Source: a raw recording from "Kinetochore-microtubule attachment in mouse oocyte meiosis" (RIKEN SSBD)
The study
The authors ask how the stability of kinetochore-microtubule attachments is regulated in time and space during meiosis I, considering bivalent stretching, Aurora B/C kinase and kinetochore phosphorylation.

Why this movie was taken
It is one of several recordings of oocytes expressing two kinetochore markers, this one from a folder named for the first 5 h of meiosis I. It was not chosen for what it shows and may be uneventful. Left: confocal fluorescence, a maximum projection of 17 planes 1.5 µm apart; green is Hec1-mEGFP (outer kinetochore), magenta is tdTomato-CENP-C (inner kinetochore). Right: transmitted light, middle plane only. No separate chromosome or microtubule marker is listed, and no treatment is stated; 'Nuf' in the file name is unexplained (possibly Nuf2). 14 frames, about 19.5 min apart, 0 to 253.2 min; the stage at time 0 is not recorded. Field 27 µm, 0.060 µm per pixel. Three frames are missing and black. Whole-field jumps are probably re-centring. Images are smoothed, gamma 0.8, with fixed contrast per channel, so a weak channel may show mostly background; bleaching is uncorrected. Projection hides depth, and the interval is too long to track individual kinetochores reliably.

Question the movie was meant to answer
Where are the inner and outer kinetochore markers, and do their positions, spacing and arrangement change over these hours of meiosis?

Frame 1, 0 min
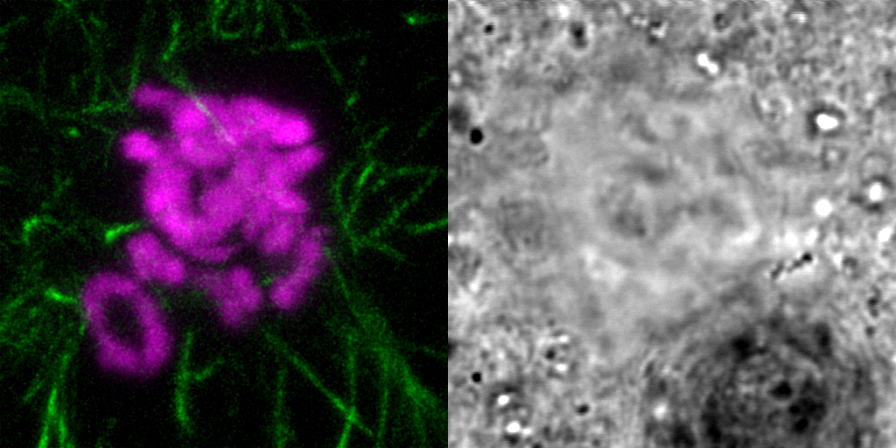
A mouse oocyte entering meiosis I carries 20 bivalents, pairs of homologous chromosomes held together by crossovers and cohesion. It lacks centriolar centrosomes, so in other work many acentriolar organising centres and chromosome-driven nucleation build the spindle. Kinetochores, with CENP-C in the inner layer and Hec1 in the microtubule-binding outer layer, must then attach homologues to opposite poles. Aurora B/C phosphorylation destabilises attachments, and the study asks how they become stable as bivalents stretch.

Here both markers spill beyond kinetochores, probably because they are expressed in excess. CENP-C coats whole condensed bivalents, including an open ring whose arms probably join at two crossovers; in sister oocytes it marks discrete foci while the nucleus is intact and coats chromatin only after nuclear envelope breakdown. Hec1 forms long cytoplasmic filaments, which sister oocytes already carry in prophase, so these are not spindle fibres. Both hide kinetochores, and layer spacing cannot be read.

The oocyte is therefore probably in early prometaphase, soon after nuclear envelope breakdown. Its bivalents are crowded into a clump about 11 µm across inside a granule-poor area, presumably the former nuclear territory. Filaments lie mostly around it, no spindle-shaped zone can be made out, and the bivalents are not aligned.

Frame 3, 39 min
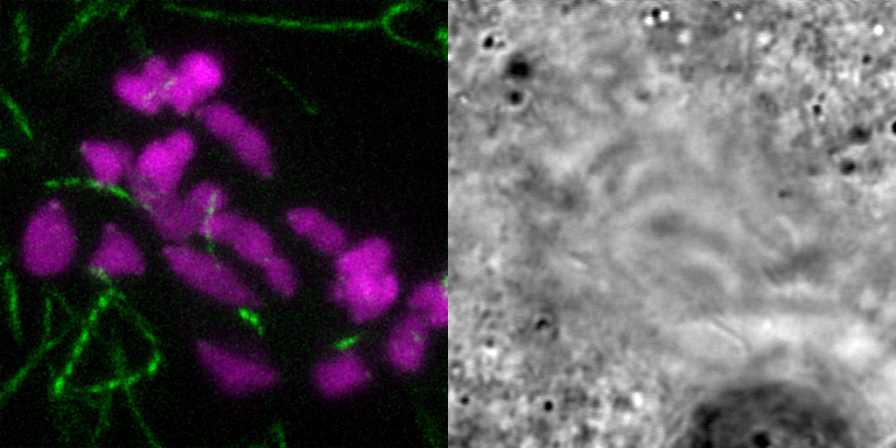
The oocyte's bivalents have dispersed along what is probably an early, already elongated spindle: the compact clump is now a loose scatter of mostly separate bodies, extending over more than 20 µm and out of the field. Several bivalents are drawn out to about 5–6.5 µm, their long axes within roughly 25–45° of one direction, which is also the long direction of the scatter. The open ring is no longer recognisable; it may have compacted, turned edge-on or left the field.

Faint diffuse Hec1 fills a zone about 14 µm wide that runs the same way and out of the field, about twice as bright beside the bivalents as in the cytoplasm far from them. It lies over the granule-poor area. Excess Hec1 bound to spindle microtubules would give this, although soluble protein in an organelle-free area could look similar.

Opposing pull may therefore already be spreading and elongating the bivalents, but loss of nuclear confinement could also disperse them, and chromosome shape could explain the length. The bright Hec1 filaments stay mainly peripheral, including an angular network whose corner meets one bivalent in projection. A few bivalent tips carry a CENP-C spot, two of them with Hec1, but paired kinetochores are not yet clear.

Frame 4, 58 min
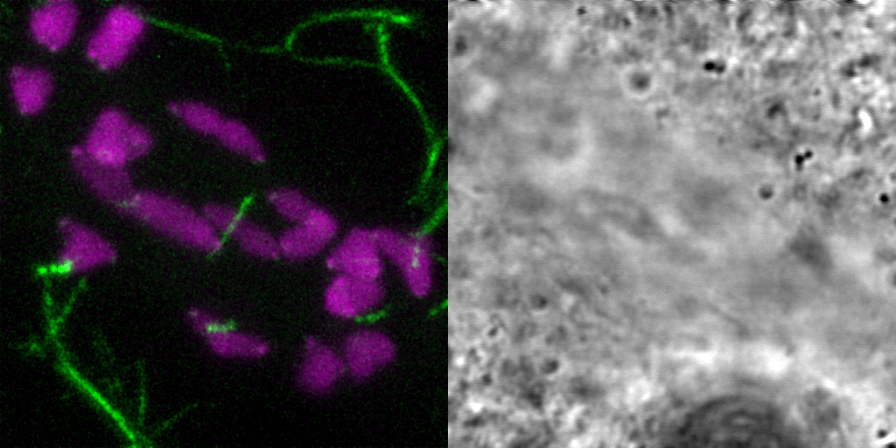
The oocyte's bivalents remain dispersed along the long axis of a faint Hec1 zone, probably a spindle that is elongated before its chromosomes have gathered. The zone still runs out of the field and is about 2.5 times as bright beside the bivalents as far from them. Three elongated bivalents lie almost parallel to one another and to the zone, about 30° to the same side.

Their kinetochores can now be placed. CENP-C spots mark bivalent tips, and Hec1 coincides with them above its level elsewhere on chromatin. Mouse chromosomes are telocentric, so these are probably centromeric ends. Both ends of the three elongated bivalents are marked, 4.6–6.0 µm apart, consistent with homologues being pulled apart along the axis. Their bodies, up to about 6–7 µm long, show no clear added stretching. Other bivalents are triangular or bent.

The bright Hec1 filaments are fewer and thicker. A branched bundle lies where the angular network was, and a long curved one borders the chromosome area on the opposite side; bundling could explain this, but so could re-centring. A beaded bundle abuts a corner of one triangular bivalent and a straight filament crosses two others, but projection could create such contacts.

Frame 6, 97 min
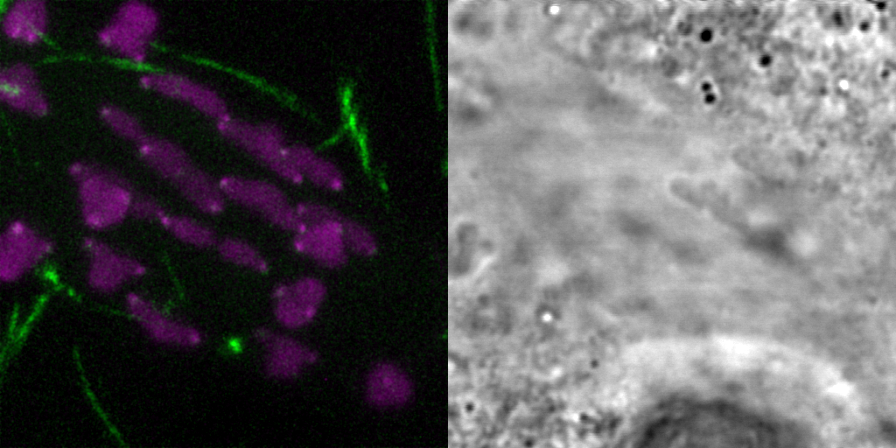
The oocyte has brought more of its central bivalents onto one axis, each with spots at one or both ends, which suggests that homologous kinetochores are drawn toward opposite poles. Measured bivalents lie within about 15° of one another and along the faint Hec1 zone, which supports a bipolar spindle better than order alone would. Tip-to-tip spacing is mostly 5.3–5.6 µm, so there is no clear added stretching.

Orientation is nevertheless ahead of gathering. The set is strung out over more than 30 µm along the axis and leaves the field, and peripheral bivalents remain rounded or triangular. In other work, bivalents first collect in a belt around the spindle equator and are stretched as the spindle elongates (PMC12457643); here many look elongated and oriented while still scattered.

Tip spots stand out more because the chromatin coat of CENP-C has faded by about 40% since 58 min while the tips have not. Bleaching alone would dim both, so CENP-C is probably leaving chromatin, or being added at kinetochores. Hec1 marks the same tips. Its bright filaments remain outside the axis of the bivalents, and attachment itself is unseen.

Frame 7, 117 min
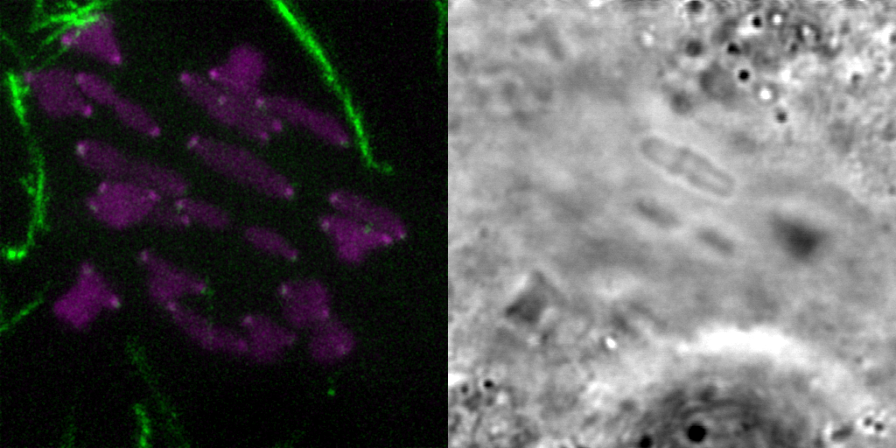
The oocyte is gathering its bivalents as it keeps them oriented: the set, more than 30 µm long at 97 min, now spans about 25 µm along the shared axis and lies wholly in the field. Pulling through kinetochores and pushing on arms are probably moving outlying bivalents inward, although they remain staggered and the outer ones are still angular.

The clearest hint of tension is a collinear pair of short bodies, each with a kinetochore spot at its far end. They nearly touched at 97 min but now lie about 1 µm apart, and their outer spots have gone from about 6.5 to roughly 7–7.5 µm, depending on which of two neighbouring spots belongs to the pair. They are probably homologues of one bivalent joined by a distal crossover and being stretched, though projection could change the spacing and two separated chromosomes would look similar. Other long bivalents measure about 5.5–6.5 µm, so some may be slightly longer than before, but general stretching is not shown.

CENP-C and Hec1 still coincide at most tips, with Hec1 sometimes slightly outward, an offset too small to read on single kinetochores. The thick Hec1-rich filaments remain peripheral, while diffuse Hec1 fills the area around the bivalents.

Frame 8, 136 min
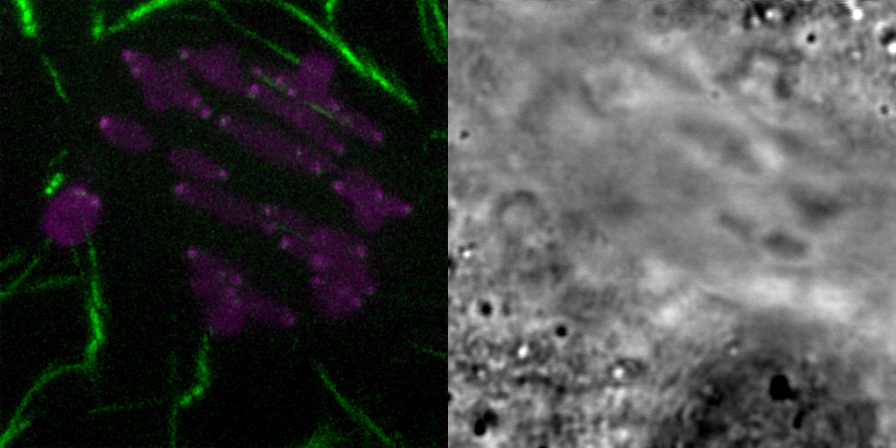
The oocyte continues to gather its bivalents and to extend their shared orientation, probably as kinetochores of homologous chromosomes engage opposite sides of the spindle. The set has shortened again, from about 25 to 20 µm along the axis, and most bivalents now follow that axis. Their centres are still spread over roughly 15 µm, so orientation remains ahead of congression. One rounded bivalent lies apart at the edge of the granule-free area, with its visible CENP-C spots near one another; it may lack opposing pull or be seen end-on.

Thin Hec1-positive filaments now run along the axis beside two groups of bivalents, within the diffuse Hec1 zone. They support parallel spindle microtubules more directly than before, although projection could place them there and kinetochore attachment is unresolved.

Two collinear short bodies with outward-facing spots about 7.7 µm apart may be the earlier gapped pair. If so, its separation has been held rather than clearly increased. A central bivalent measures about 6.2 µm between spots, so general stretching remains undemonstrated.

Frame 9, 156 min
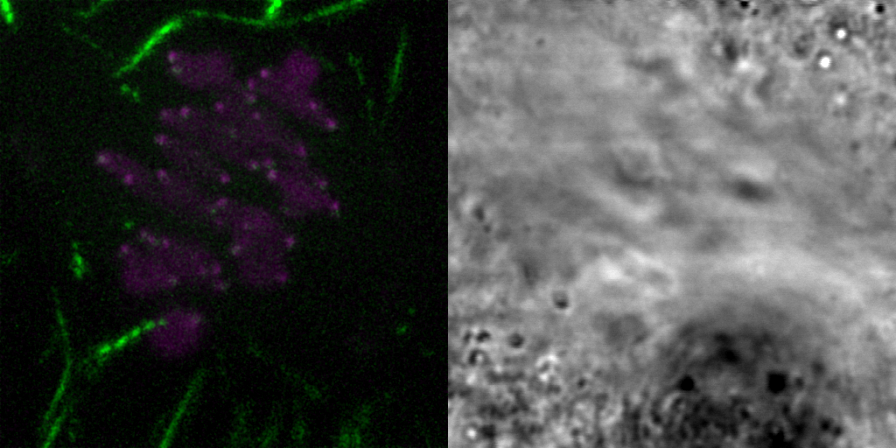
The oocyte keeps gathering its bivalents, and they now form their tightest group: apart from one rounded outlier, the set has shortened along its shared axis from about 20 to 15 µm, against more than 30 µm an hour earlier. Bivalent centres are spread over roughly 9 µm, forming a broad, uneven band. Probably opposing pulls on homologous kinetochores and pushing on chromosome arms are moving bivalents toward the spindle equator. Rotation in depth could exaggerate this last step, but hardly a shortening carried through four successive views while the set's width stayed near 20 µm.

Many CENP-C and Hec1 spots face outward on both sides of the band, as bioriented kinetochores would, but others remain inside it, so the plate is incomplete. Crowding hides the gapped pair and makes individual lengths unreliable, giving no evidence of added stretching.

The outlier, perhaps the rounded bivalent seen earlier, now lies beside the band and meets the end of a Hec1-rich filament in projection. Attachment there is unproven. The thin axial filaments are no longer evident, although the diffuse Hec1 zone around the bivalents persists.

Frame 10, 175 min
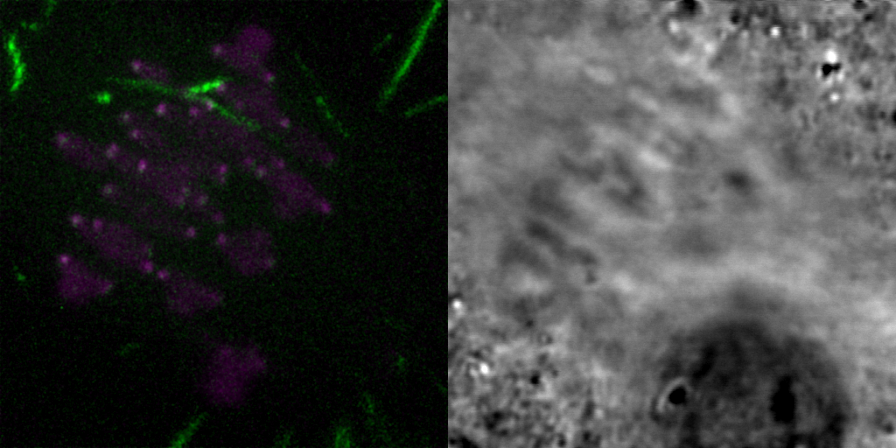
The oocyte has kept its bivalents oriented but has not tightened them into a plate, so congression seems to have paused or slipped back slightly. Excluding the outlier, the set now spans about 17 µm along the shared axis, against 15 µm before, with wider gaps between bivalents. It is still far more gathered than earlier, when it spread over 25 µm or more. Kinetochores probably still oscillate and lose weak attachments, although rotation in depth could cause a change this small.

CENP-C spots still mark opposite ends of several bivalents, consistent with opposing pull. One with spots about 5 µm apart shows no added stretching.

The probable outlier is now lobed, lies farther from the set and no longer meets a Hec1-rich filament, which argues against a lasting attachment there. Instead, a branched filament crosses bivalents at the far end of the band, one branch roughly along their axis and near CENP-C spots, but projection leaves contact unproven. The brightest filaments are otherwise scarcer, which may release Hec1 or simply reflect a different view.

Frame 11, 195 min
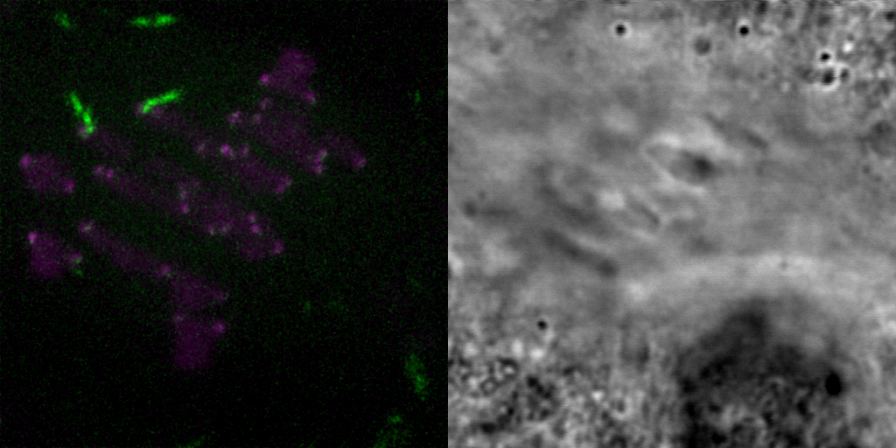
The oocyte is sorting its bivalents into opposing orientations more clearly, but is not tightening them at an equator. Several narrow, parallel bivalents now carry CENP-C spots at both ends, about 5.5 µm apart, so opposing pull on their homologous kinetochores probably persists. That separation is within the earlier range, and others measure only about 3 µm between spots. These shorter ones lie at the margins of the set, so they may be under less tension there, or be tilted in depth. Some ends show doublets that could be sister kinetochores, though overlapping bivalents could also produce them.

The set spans roughly 19 µm along its axis, with centres staggered over about 15 µm. Some of the gathering reached at 156 min has therefore been lost, though not most of it. The probable outlier has closed its gap and abuts the neighbouring bivalent, with two CENP-C spots about 2.5 µm apart, perhaps recaptured by the spindle or merely brought close by rotation.

The branched Hec1 filament is gone; two short Hec1-rich bundles instead meet bivalent tips on one side, but attachment remains unproven.

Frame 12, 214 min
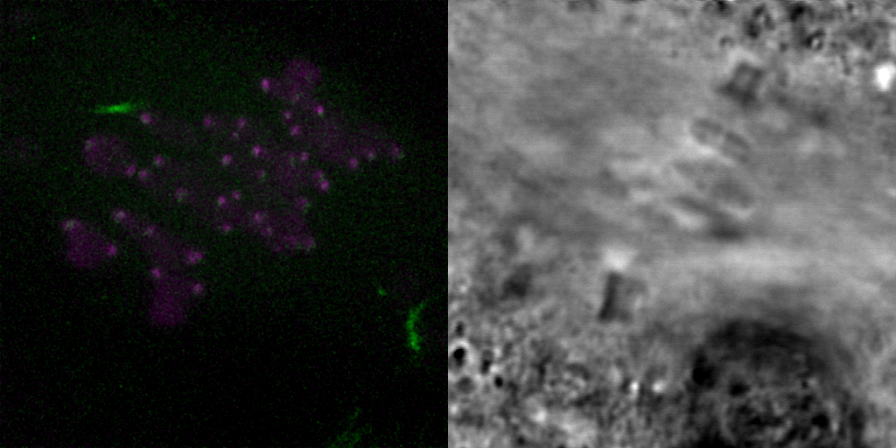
The oocyte keeps opposing pull on its bivalents, and that pull now appears to include the former outlier. Its two CENP-C spots, about 2.7 µm apart, lie nearly parallel to the shared axis, favouring capture by the spindle over chance proximity. This bivalent and others at the set's margins keep kinetochores about 3–3.5 µm apart with chromosome arms bulging outward, while long, narrow bivalents have spots about 5 µm apart, without clear added stretching.

Position on the spindle may set this difference: in other work on mouse oocytes, bivalents in the inner region of the spindle equator stretch earlier than those in its outer region (PMC12457643). Bivalents held at the spindle surface would keep their kinetochores on it and their arms outside, as here. Crossover position could act too, since a crossover near the centromere limits how far kinetochores can part, and this view cannot separate the two.

Roughly 35–45 discrete spots are visible, close to the 40 expected if sister kinetochores act as single units. Hec1 coincides with many, but layer spacing is unresolved on single kinetochores. Diffuse Hec1 outlines a spindle-like zone around most of the set. The set still spans about 18 µm without forming a plate. One Hec1-rich bundle ends near a bivalent tip, its attachment unproven.

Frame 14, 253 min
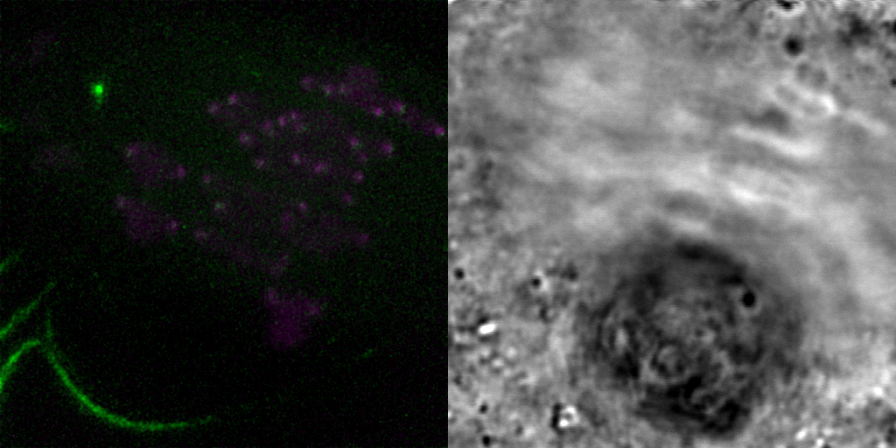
The oocyte is holding its bivalents under opposing pull rather than progressing to a plate: most remain parallel to the shared axis, still spanning roughly 16–18 µm along it, with no sign of homologues separating. Diffuse Hec1 now outlines a spindle-like zone about 17 µm wide that encloses most of them and runs along the same axis to the field's edge. In other work, kinetochore attachments in mouse oocytes become stable gradually from late prometaphase to the end of metaphase (PMC12214816), so this would fit an oocyte still engaging, releasing and re-engaging microtubules.

Two bivalents near one end of the set, probably the two bulging ones seen there before, have CENP-C spots about 3.2–3.4 µm apart instead of roughly 3. That may be slight stretching, but tilt in depth could produce it, and another bulging bivalent measures about 2.8 µm. A long bivalent stays near 5.3 µm. Both bulging bivalents stay toward one pole, so opposing pull has not centred them.

Hec1 still coincides with several weak tip spots, without a measurable offset from CENP-C. Its most conspicuous structure, a forked, curved filament over 12 µm long, lies outside the bivalent set, arguing against it being a kinetochore fibre. CENP-C has dimmed at tips as well as on chromatin, so bleaching or depth probably explains this last loss.

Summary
A mouse oocyte must turn 20 bivalents so that homologous kinetochores face opposite poles, without centriolar centrosomes. Here the bivalents began as a clump about 11 µm across (0 min), probably soon after nuclear envelope breakdown. By 39 min they had scattered along an elongated zone of faint diffuse Hec1, about 14 µm wide, that probably marks an early spindle; it persisted, aligned with the bivalents, through 253 min. Several bivalents were already long and roughly parallel at 39–58 min, and by 97–136 min most shared the axis, implying opposing pulls, although attachments were never seen directly. Gathering followed: the set shortened from more than 30 µm (97 min) to 25, 20 and 15 µm (117, 136, 156 min), then relaxed only to about 16–19 µm. A rounded outlier at 136 min was probably drawn into the array by 195–214 min. Long bivalents stayed mostly 5–6 µm between spots. No plate formed and no homologues visibly separated.

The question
The movie answers this partly. Arrangement is clearest: CENP-C marks bivalent ends, and its spots change from hidden in the clump (0 min) to opposed along a common axis (from 58 min in a few bivalents, most by 136 min), gathered but not in a plate at 253 min. CENP-C also coats chromatin, which masks early spots; the coat faded about fivefold from 58 to 214 min while tip spots lost little, so bleaching alone does not explain their emergence. Hec1 coincides with CENP-C at tips from 58 min, but is also diffuse in the spindle-like zone and brightest in cytoplasmic filaments. Single kinetochores do not give layer spacing; averaged over 38 opposed pairs, Hec1 lies only about 0.05 µm farther out in projection, with no reliable change over time. Spacing between homologous kinetochores is mostly 5–6 µm in long bivalents and 3 µm in bulging ones, with only possible slight increases (117, 253 min). Attachment stability is not answered.

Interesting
1. Hec1-rich filaments lie mainly outside the bivalent set, and their visible length fell from over 200 to about 20 µm (0, 214 min). Sister oocytes already carry them in prophase, so they are not spindle products. Excess Hec1, perhaps with Nuf2, may bundle microtubules or self-assemble, then move to spindle and kinetochores. Confidence is high that they exist and decline, low on cause. Tubulin co-labelling, nocodazole, lower expression and a microtubule-binding mutant would test this.

2. Bivalents looked elongated and oriented before they gathered (39–156 min). The usual order is a belt first and stretching later (PMC12457643), and in a sister oocyte bivalents stayed compact around a clear centre for over two hours. This spindle may have elongated unusually early, or excess Hec1 may have altered attachments. Confidence is moderate for the order and low for the cause. Three-dimensional tracking every 1–2 min, with a spindle marker and uninjected controls, would test it.

3. Some bivalents keep kinetochores about 3 µm apart with bulging arms, while others are long and narrow (195, 214 min). The short ones lie at the margins of the set, so weaker pull at the spindle surface may explain them (PMC12457643); crossover position and tilt are alternatives. Confidence is moderate for the pattern. Mapping bivalent position, crossover site (MLH1 foci) and spacing in 3D would separate these.

